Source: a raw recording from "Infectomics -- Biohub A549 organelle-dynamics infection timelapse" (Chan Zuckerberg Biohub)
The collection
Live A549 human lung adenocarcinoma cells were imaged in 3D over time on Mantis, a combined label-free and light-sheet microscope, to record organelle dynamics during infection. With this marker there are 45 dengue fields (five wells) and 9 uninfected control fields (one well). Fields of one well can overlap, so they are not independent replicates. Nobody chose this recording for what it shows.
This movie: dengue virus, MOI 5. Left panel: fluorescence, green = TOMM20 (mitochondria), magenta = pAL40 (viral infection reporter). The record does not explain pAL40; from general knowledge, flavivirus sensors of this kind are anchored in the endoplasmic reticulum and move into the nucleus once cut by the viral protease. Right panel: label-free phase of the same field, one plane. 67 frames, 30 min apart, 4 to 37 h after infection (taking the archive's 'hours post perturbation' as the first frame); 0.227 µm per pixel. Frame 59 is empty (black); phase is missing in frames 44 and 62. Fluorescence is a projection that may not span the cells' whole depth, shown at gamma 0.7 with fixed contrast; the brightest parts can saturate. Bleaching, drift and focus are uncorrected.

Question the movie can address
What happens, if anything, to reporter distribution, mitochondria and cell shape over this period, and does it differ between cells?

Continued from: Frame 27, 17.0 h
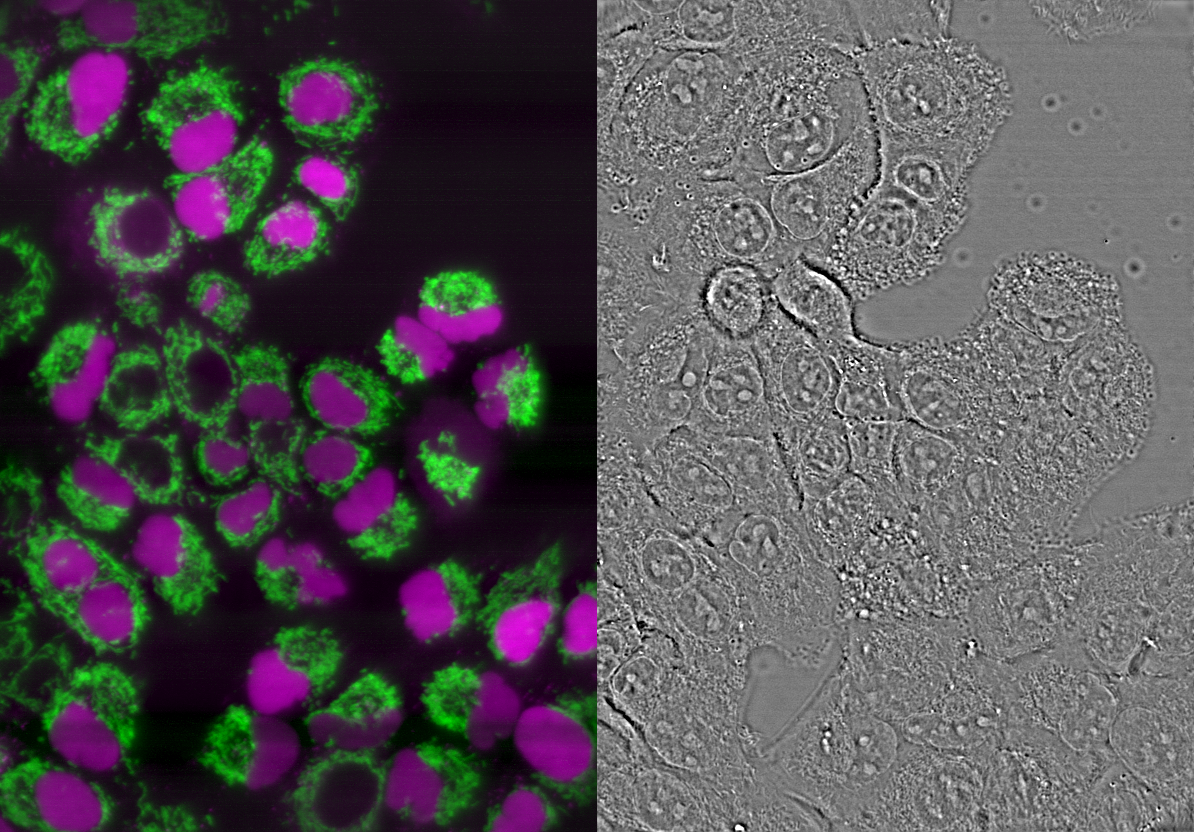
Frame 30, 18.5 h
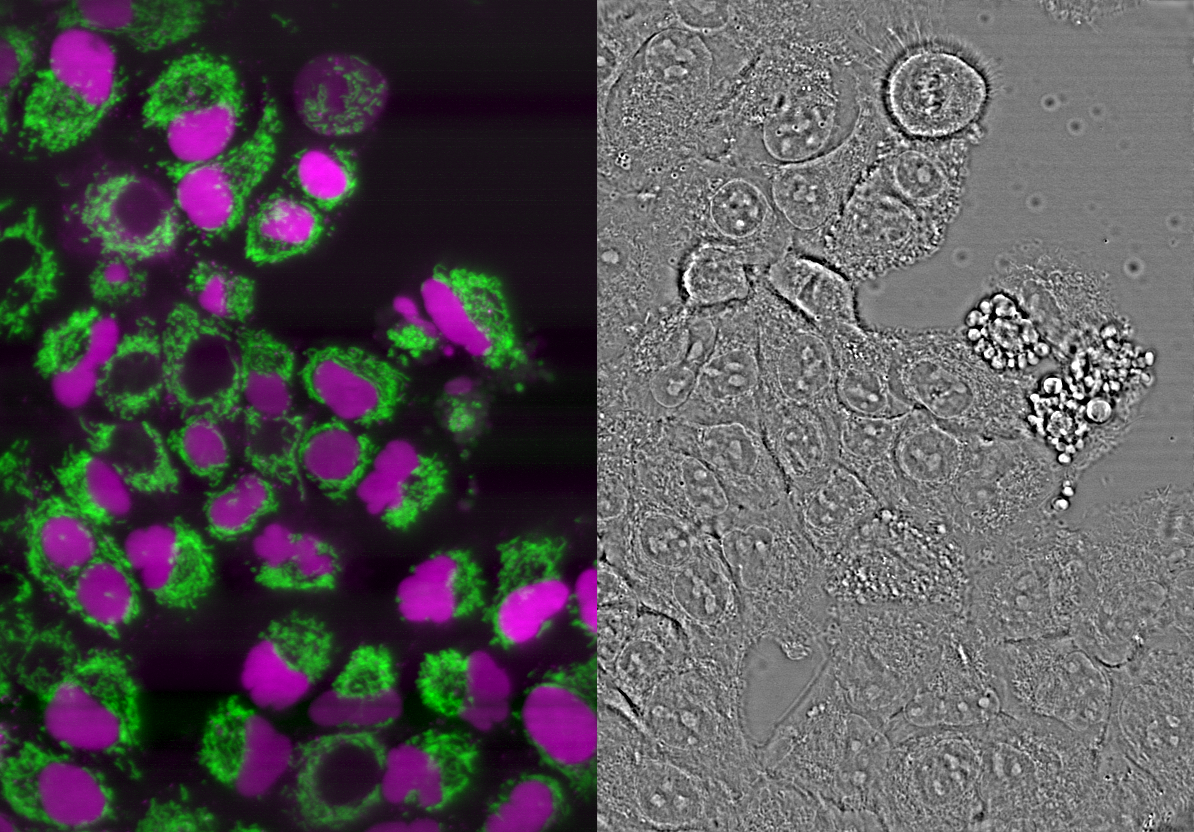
The first clear deaths strike recently divided responders at the free edge. The daughter that lost nuclear pAL40 at 17.0 h refills its lobed nucleus by 17.5 h and its mitochondria reopen, supporting nuclear envelope rupture with rapid repair. The reprieve is brief: by 18.0 h it and its sister have both become grape-like masses of blebs with shrunken mitochondrial clumps. One upper free-edge daughter leaks reporter at 18.0 h and blebs by 18.5 h, while its sister keeps an intense nucleus. The speed and form suggest apoptosis, but nothing here reports caspases or shows that dengue caused it. All three were born in the mitoses of 14.5 to 15 h, so a defective division could contribute; two uninfected fields imaged on the same schedule show no comparable cluster of deaths by this time, which makes light stress alone less likely.

The granular responder below the island also leaks at 18.0 h and refills a lobed nucleus by 18.5 h, so rupture is not immediately fatal.

Meanwhile, the outermost upper-cluster cell reaches metaphase by 18.5 h, its reporter dispersed. The bridging pair's faint sibling starts to flatten and gains a small nuclear signal, strengthening the case that its parent was responding.

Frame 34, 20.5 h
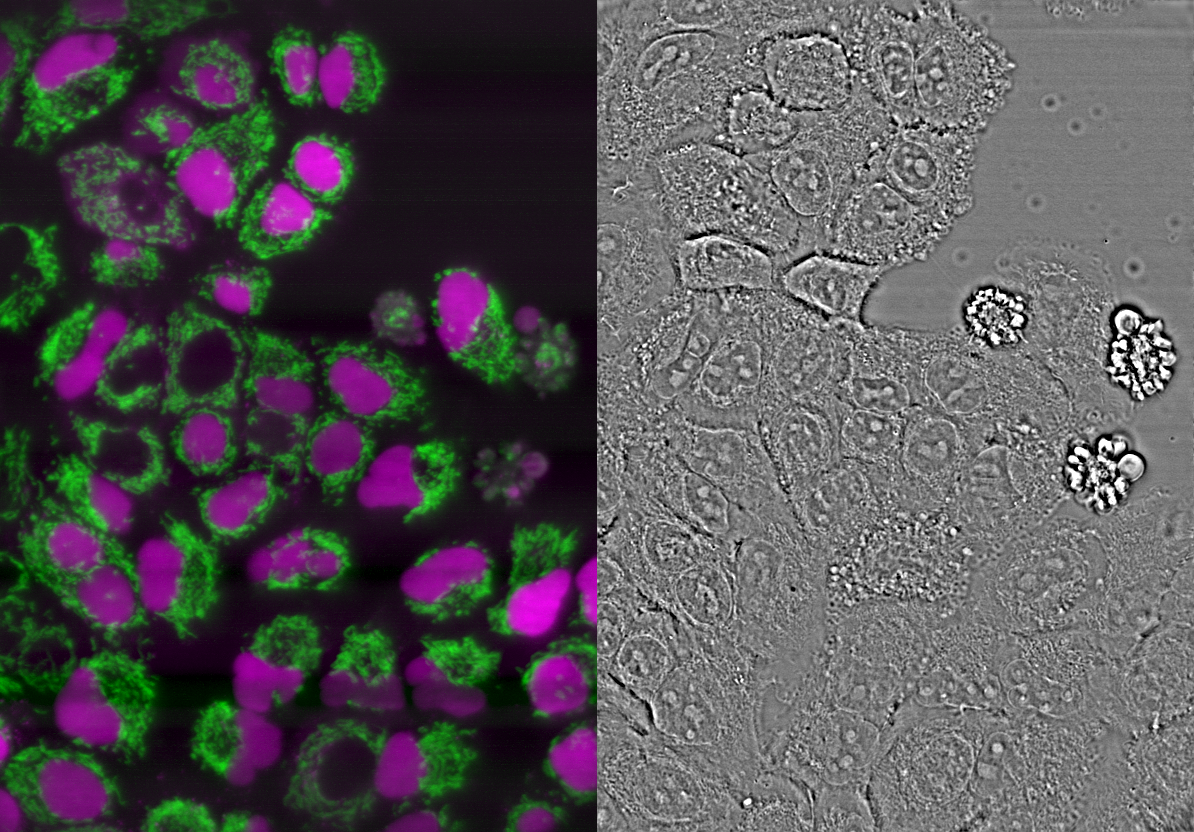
Nuclear pAL40 still allows a full division, and no further cell is seen to die in this interval. The outermost upper-cluster cell divides by 19.0 h, and its daughters flatten with refilled nuclei by 19.5 h. Its inner neighbour reaches metaphase at 20.0 h and splits by 20.5 h, while a bright lower-right cell rounds by 19.5 h and its visible daughter has refilled by 20.5 h. The hazy upper-cluster cell loses its nuclear outline at 20.5 h, probably entering mitosis.

The three dead free-edge cells contract into separate blebbed bodies with fading TOMM20 and remnants of reporter. Apoptosis thus stays local; the sister of one and the granular responder survive. The bridging pair's slow sibling finally flattens, with a stronger nuclear signal.

Many responders now have indented nuclei pressed against dense, one-sided mitochondria, whereas several dark nuclei are round and ringed. Perinuclear viral membranes might deform them, but some responders also stay round, and one-sided mitochondria predate the reporter shift and occur in uninfected fields too, so the mitochondrial arrangement itself is not a sign of infection.

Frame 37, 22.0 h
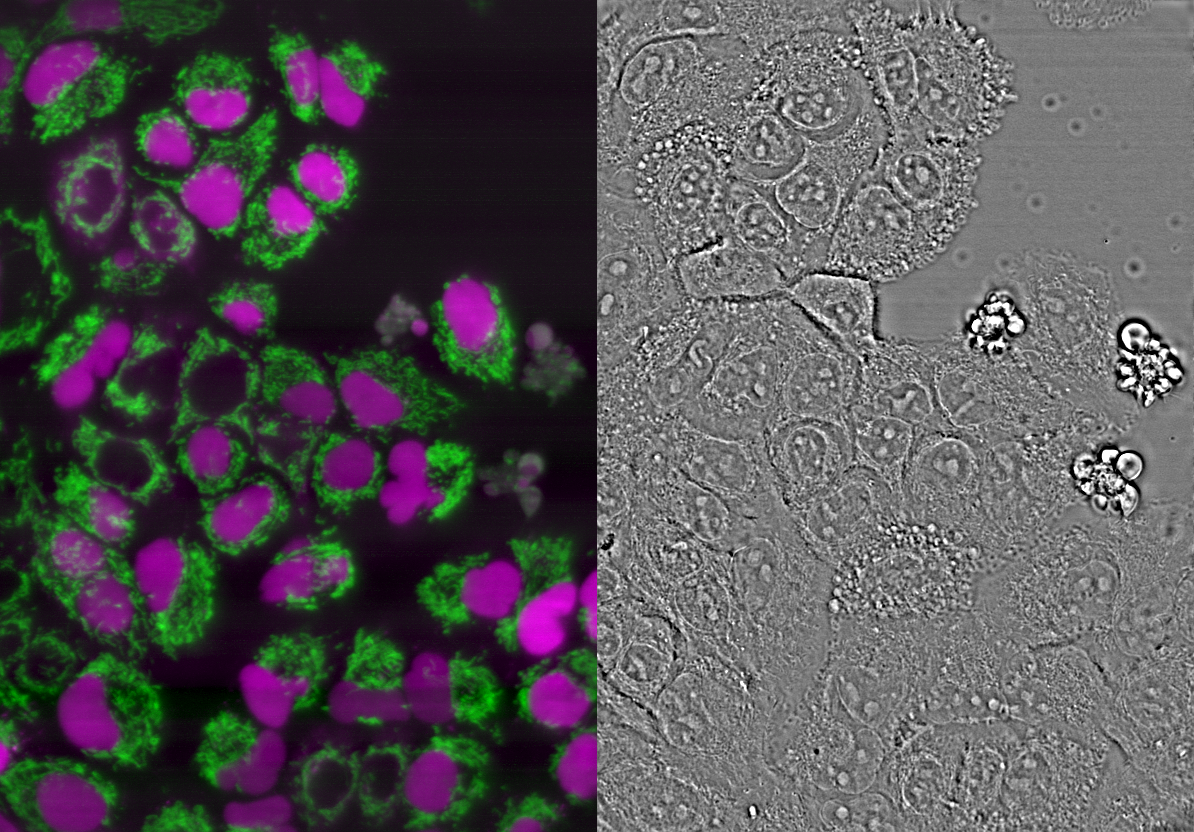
The hazy upper-cluster cell provides the clearest sign yet that cells differ in reporter cleavage, not just in reporter level. It divides by 21.0 h, confirming the suspected mitosis, and by 22.0 h both daughters have rebuilt nuclei only about as bright as the surrounding cytoplasm, leaving a visible haze. Their inner neighbours, separated at 20.5 h, instead refill their nuclei by 21.0 h and flatten; at 22.0 h those nuclei are five to six times brighter than their cytoplasm. Most of the hazy pair's reporter is therefore probably still uncut and ER-anchored, from absent, late or weak infection; envelope breakdown alone does not load nuclei.

A dark-nucleus cell near the lower edge rounds by 21.0 h and splits by 21.5 h; its daughters stay dark, but low expression makes them less informative.

Several responders' nuclei keep changing shape: the granular responder's sister, which lies near the free edge, becomes deeply lobed beside its dense mitochondrial crescent, so two of the most misshapen nuclei come from one division. A lower-right nucleus instead rounds up as it shifts off its mitochondria. Indentation is thus dynamic and not uniformly progressive. Mitochondria remain threaded, and no further cell is seen to die.

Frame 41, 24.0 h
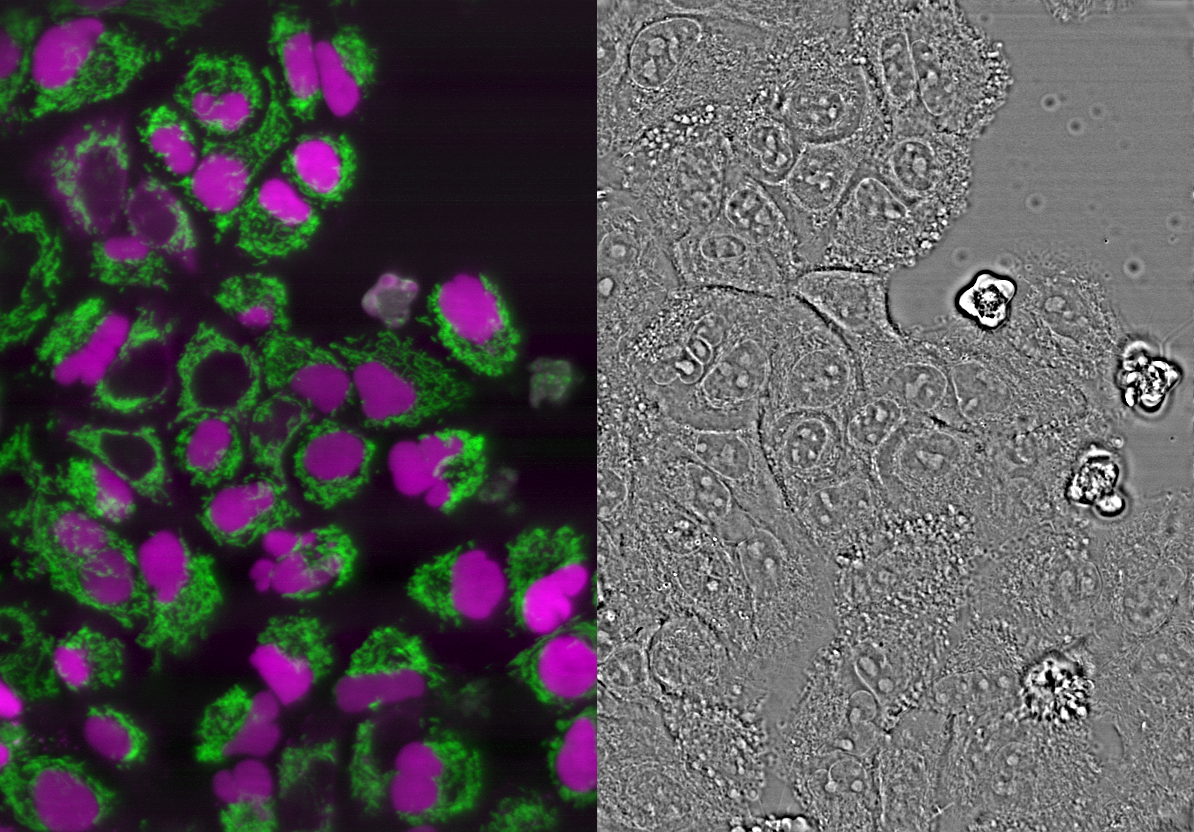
Responders now diverge sharply, one dying while another still divides. Below the island, the right-hand cell of two touching responders is intact at 22.5 h; by 23.0 h it has become a blebbed mass, its nuclear pAL40 almost gone and its TOMM20 network clumped, and both signals fade by 24.0 h. Another blebbed body appears at the left margin from 22.5 h. Such rapid collapse resembles the earlier apoptosis-like deaths, although the cause is unproven. The touching neighbour keeps its nucleus and mitochondrial network.

In contrast, a lower-left responder loses its nuclear fill while tapered at 23.0 h, forms two round daughters by 23.5 h and both have compact refilled nuclei by 24.0 h.

The granular responder's nucleus goes from oval to several lobes and buds, and its sister's nucleus becomes more deeply cleft, with mitochondria lying along its clefts. Both still hold pAL40, so deformation outpaces any lasting envelope failure; perhaps a weakened lamina or crowding perinuclear membranes contribute. The hazy pair flattens with nuclei now clearly dimmer than the cytoplasm, so its reporter is still mostly outside. One bridging daughter's nuclear signal strengthens as it spreads, supporting a late response.

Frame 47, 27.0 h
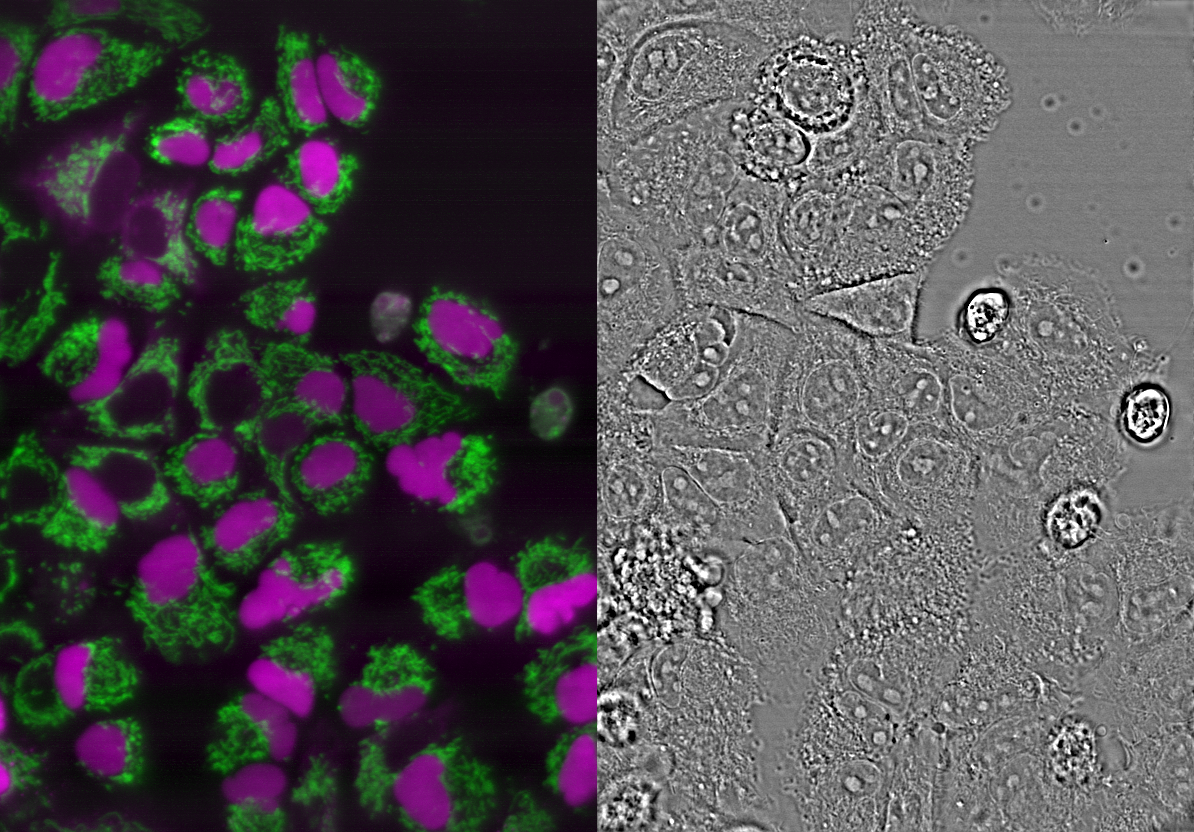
Death now takes cells inside the sheet. A large responder near the lower left corner, intact at 25.5 h, has collapsed into a blebbed remnant by 26.0 h. Above it, two touching filled nuclei, which share one mitochondrial network and so probably one cell, still hold pAL40 at 26.0 h. By 26.5 h the reporter is gone, TOMM20 is reduced to scattered specks and phase shows a single broad blebbed mass, an apoptosis-like collapse within one interval.

In the upper cluster, one responder becomes diffuse and round at 26.0 h, and an extra compact filled nucleus is present by 27.0 h, probably a division. Two neighbours thicken and develop beaded margins while keeping filled nuclei, so they are retracting rather than in mitosis; stress is possible.

The granular responder's separate nuclear buds merge back into a broader lobed mass, and a nearby nucleus grows a knob at 26.0 h, then rounds. Nuclear deformation is therefore partly reversible. Central dark nuclei and the hazy pair still exclude pAL40, with threaded mitochondria.

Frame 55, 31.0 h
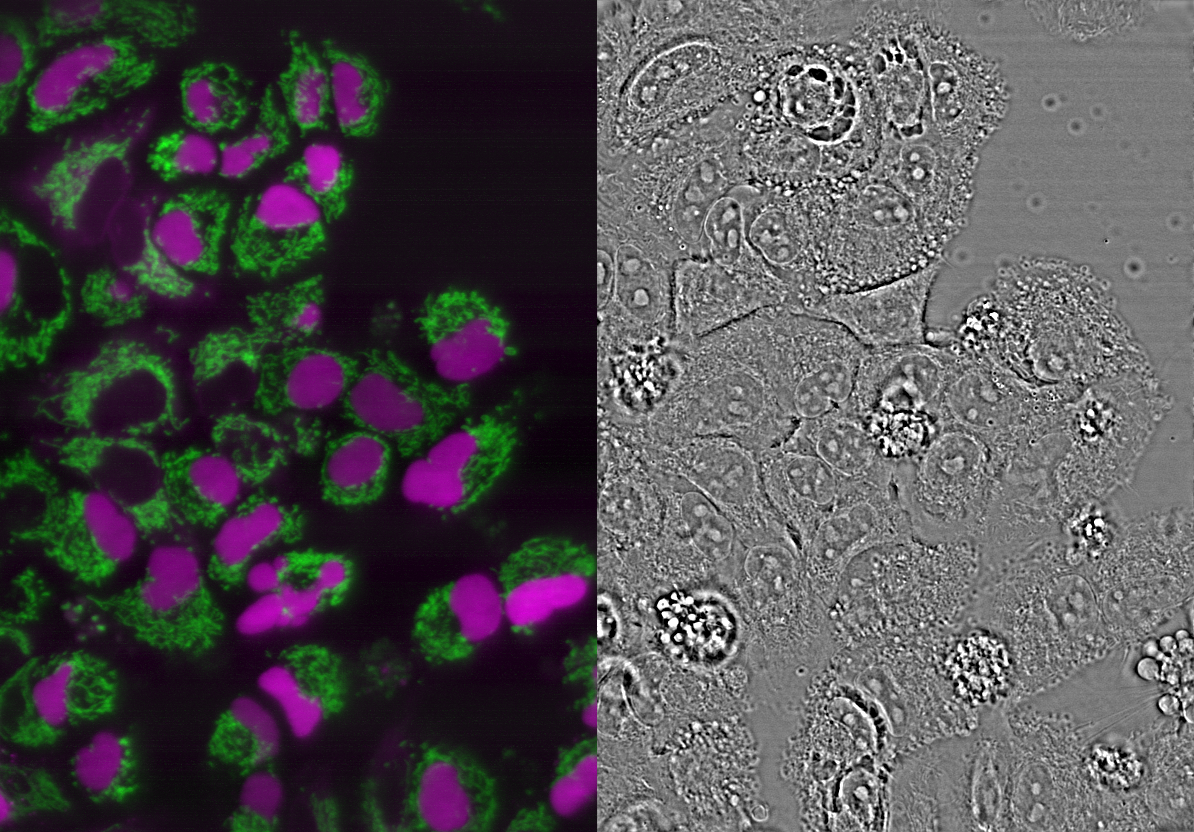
Deaths become more frequent, each collapsing within about an hour. Below the island, one responder is intact at 28.5 h; at 29.0 h it is already blebbing, with a shrunken nucleus and clumped mitochondria, and it is a compact blebbed mass by 29.5 h. A responder left of the central cells also collapses by 29.5 h, and one at the right edge blebs by 31.0 h. A central cell with only faint nuclear pAL40 dies by 30.5 h, so strong reporter is not required for death; one such cell cannot show whether brightness raises the risk. Infection remains a plausible but untested cause.

Two free-edge corpses abruptly lose their remaining fluorescence and refractility at 27.5 h, probably as their membranes rupture (secondary necrosis).

By contrast, a dark-nucleus central cell thickens at 28.0 h as its mitochondria break up, and by 28.5 h it has apparently divided; its ring-shaped daughters still exclude pAL40.

The granular responder's nucleus splits into buds again yet retains reporter, so its merging was temporary. In the upper cluster, one retracted cell re-spreads while another retracts, so thickening does not commit a cell to death. Surviving cells keep threaded mitochondria.

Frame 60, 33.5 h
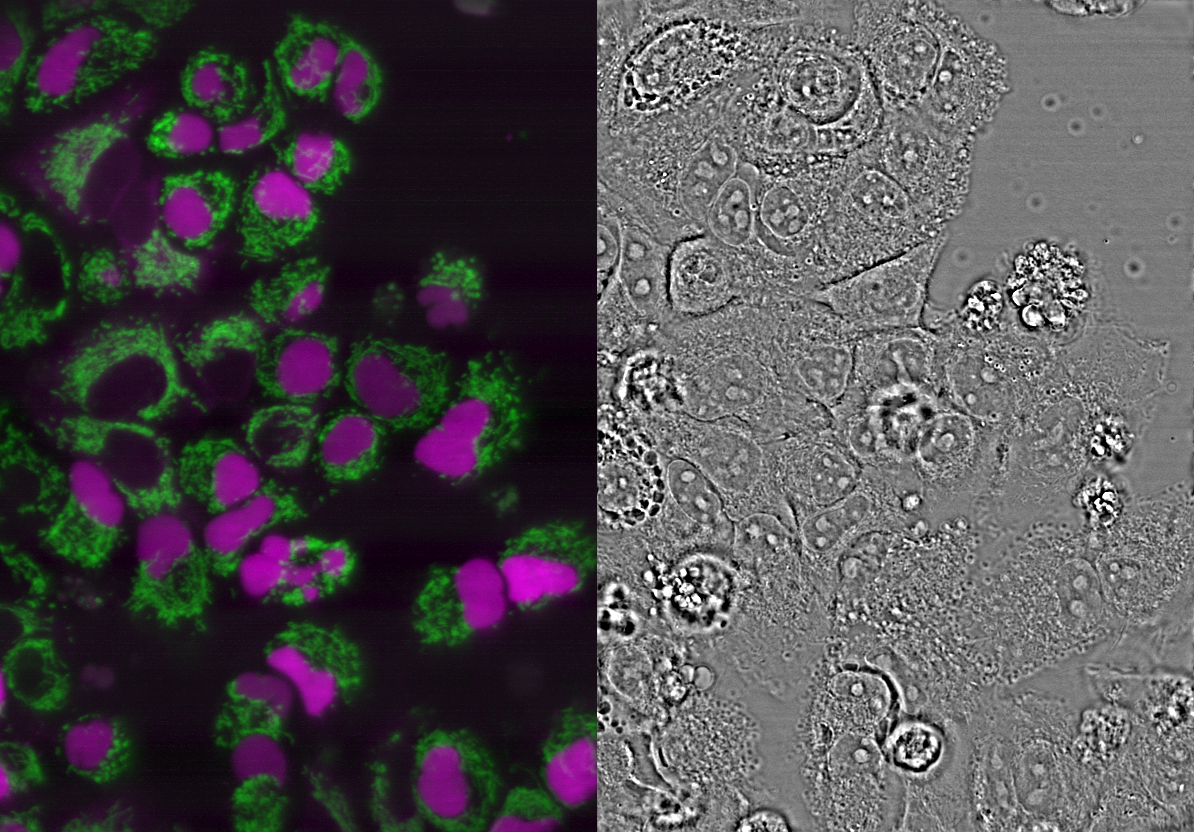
Death removes the last daughter of the two free-edge mitoses of 14.5 to 15 h: the upper daughter that survived its sister still has a filled nucleus at 32.5 h, though its edge is already beaded. By 33.5 h it is a blebbed mass with dimmer, lobed reporter and contracted TOMM20; the intervening frame is empty, so the collapse took an hour at most. At the right edge, the earlier dying cell is a round blebbed corpse by 32.0 h. By 32.5 h a pale, smooth balloon holding diffuse signal has swollen out beside its shrunken TOMM20 remnant, and by 33.5 h the balloon is nearly gone. This swelling suggests membrane failure and secondary necrosis.

A lower-left nuclear fill also disappears by 33.5 h beside blebbed debris and an intact dark-nucleus cell with ringed mitochondria, so death is more likely than reversal of the reporter.

In the upper cluster, one retracted cell flattens again; the other loses its beads but stays thick and domed, while the large outer cell becomes beaded. This stress-like state is therefore reversible in some cells only so far. The granular responder rearranges its nuclear buds around its mitochondria yet retains pAL40. Most survivors keep threaded networks, central dark nuclei stay dark, and no clear mitosis appears.

